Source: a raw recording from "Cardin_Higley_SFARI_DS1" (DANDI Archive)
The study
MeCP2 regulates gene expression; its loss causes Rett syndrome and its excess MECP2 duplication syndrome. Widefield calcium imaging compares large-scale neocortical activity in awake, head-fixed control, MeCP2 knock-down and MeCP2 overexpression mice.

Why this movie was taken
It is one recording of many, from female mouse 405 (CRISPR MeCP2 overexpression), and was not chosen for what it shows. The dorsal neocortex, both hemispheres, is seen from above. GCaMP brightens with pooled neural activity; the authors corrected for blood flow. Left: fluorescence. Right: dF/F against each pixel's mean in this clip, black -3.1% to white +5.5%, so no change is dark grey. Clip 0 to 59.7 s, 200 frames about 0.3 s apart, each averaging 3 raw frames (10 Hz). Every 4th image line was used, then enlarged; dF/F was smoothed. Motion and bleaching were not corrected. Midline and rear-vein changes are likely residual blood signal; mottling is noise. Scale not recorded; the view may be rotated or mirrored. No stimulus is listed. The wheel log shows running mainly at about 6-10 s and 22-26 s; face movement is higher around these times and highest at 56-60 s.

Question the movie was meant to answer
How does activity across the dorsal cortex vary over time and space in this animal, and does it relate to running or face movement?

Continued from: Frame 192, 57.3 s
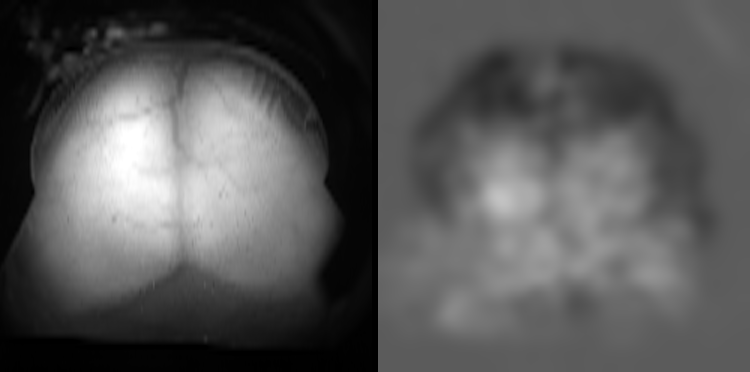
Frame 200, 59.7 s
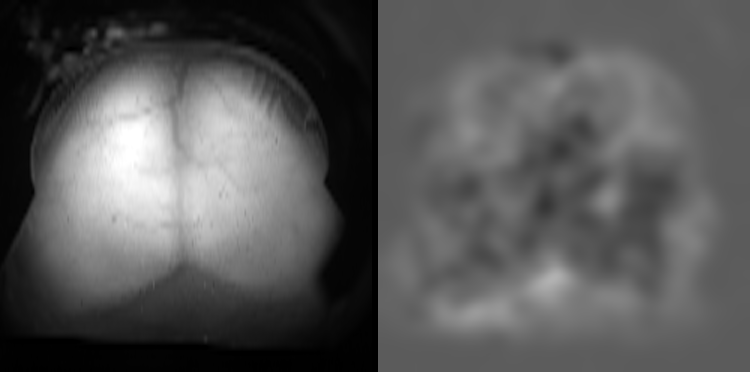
Sensorimotor populations lose the peak of their burst while the log puts face movement at its highest, yet much of the cortex stays above average until just before the clip ends. At 57.6 s the focal patch in the hemisphere with brighter raw fluorescence has faded into a broad rise over central and posterior cortex of both hemispheres. Central cortex is still about 1.4% above average at 58.5 s, then weakens to about half that from 58.8 s, when paired patches beside the midline are low. Adaptation, inhibition or reduced limb feedback could end the strongest firing, so face movement alone does not hold it at its peak.

Frontal cortex recovers from about 1% below average at 57.6 s to about 1% above it by 58.8 s, but the rim and frontal midline brighten with it, so part of this is probably not neural. The rear margin peaks near 58.5 s and stays bright while central cortex quiets, which favours residual blood signal or brain movement there.

At 59.7 s central cortex averages near its mean, with low patches near the midline and laterally and a small raised central-lateral patch in the other hemisphere, perhaps a somatosensory population still firing. Across the minute, activity rises around both runs, but similar bursts outside them show that locomotion is not required; most of these larger rises fall in periods of raised face movement.

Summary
Cortical neurons in both hemispheres fire under shared thalamic, callosal and neuromodulatory input, and GCaMP reports their pooled calcium. Over this minute, activity alternated between quiet periods and brief, largely bilateral rises.

From a trough at 5.4 s, central-lateral cortex, probably somatosensory, brightened as the first run began (6.0-6.3 s), and most cortex was low by 10.8 s. Without running but with raised face movement, central and posterior populations then burst together from 16.5 s, peaked near 17.1 s and were well below average by 18.3 s. Around the second run, central cortex rose from 22.5 s, central and posterior cortex peaked at 23.7 s, frontal cortex peaked at 26.7 s, and most cortex was low by 28.8-29.1 s.

From 27.9 to 37.8 s, three bright-then-dark swings were strongest along veins and the rim, so they were probably largely vascular or movement-related; a smaller dip of this kind came at 42.3 s. Activity was otherwise modest around 39-45 s. Central cortex of both hemispheres burst again at 48.6-48.9 s, followed by paired frontal bands at 50.4-51.0 s and a posterior-weighted rise at 53.1-53.4 s. The strongest sensorimotor burst, from 55.2 s, changed sides by 56.4 s and had lost its peak by 58.8 s.

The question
The movie answers this partly. Activity varies within a second and over several seconds, mostly in matching areas of both hemispheres, with frontal cortex often differing from central and posterior cortex (17.1-18.3, 23.7-27.0, 50.4-51.0 and 57.0 s).

Both runs coincide with rises (6.0-9.6 and 22.5-27.0 s) followed by drops (10.8 and 28.8-29.1 s), so a link to running is plausible. However, the second rise was strong by 22.8-23.7 s, when the wheel averaged only 1 cm/s, and the bursts at 16.5-17.7, 48.6-48.9 and 55.2-57.0 s show running is not required.

Face movement is the better match. Across two-second averages, cortex-wide activity follows it (correlation about 0.7, and still about 0.65 without the running periods and final four seconds), whereas the correlation with running speed is about 0.3. The bursts at 16.5-17.7, 48.6-48.9 and 55.2-57.0 s all fall in periods of raised face movement. This agrees with other mice, in which face movement predicts cholinergic and noradrenergic axon activity better than walking speed (PMC10238096). The match is not strict: broad rises at 30.3-31.2 and 53.1-53.4 s came without raised face movement, and the last burst weakened while it stayed high. Veins follow face movement at least as closely as cortex does, so residual blood or movement signal may inflate the link. Two runs and coarse behavioural timing prevent firm conclusions, and one animal cannot show an MeCP2 effect.

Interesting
1. Frontal-lateral cortex stayed near average while central and posterior cortex peaked (23.7-24.0 s), and fell below average while central cortex was still active (57.0-57.3 s). This could mean local inhibition or drive that favours sensory areas. Confidence is moderate, because another recording of this mouse shows the same contrast during running, but the rim darkened too at 57 s. Test it by averaging many bursts with motion and blood corrections, then recording frontal inhibitory neurons.

2. The strongest sensorimotor patch passed between hemispheres from 55.2 to 56.4 s. A limb movement shifting sides, or callosal relay, could produce this. I am fairly confident of the shift but not of its cause. Synchronised limb video and callosal silencing would separate these explanations.

3. The bursts at 16.5-17.7 and 48.6-48.9 s were strong and bilateral without running. Facial movement with its arousal could have driven them, or an internal excitatory wave ended by inhibition or adaptation. Confidence in neural activity is fairly high, but low for the mechanism. Test it with frame-by-frame face and pupil tracking and multi-site electrical recordings, comparing many such events with littermate controls.

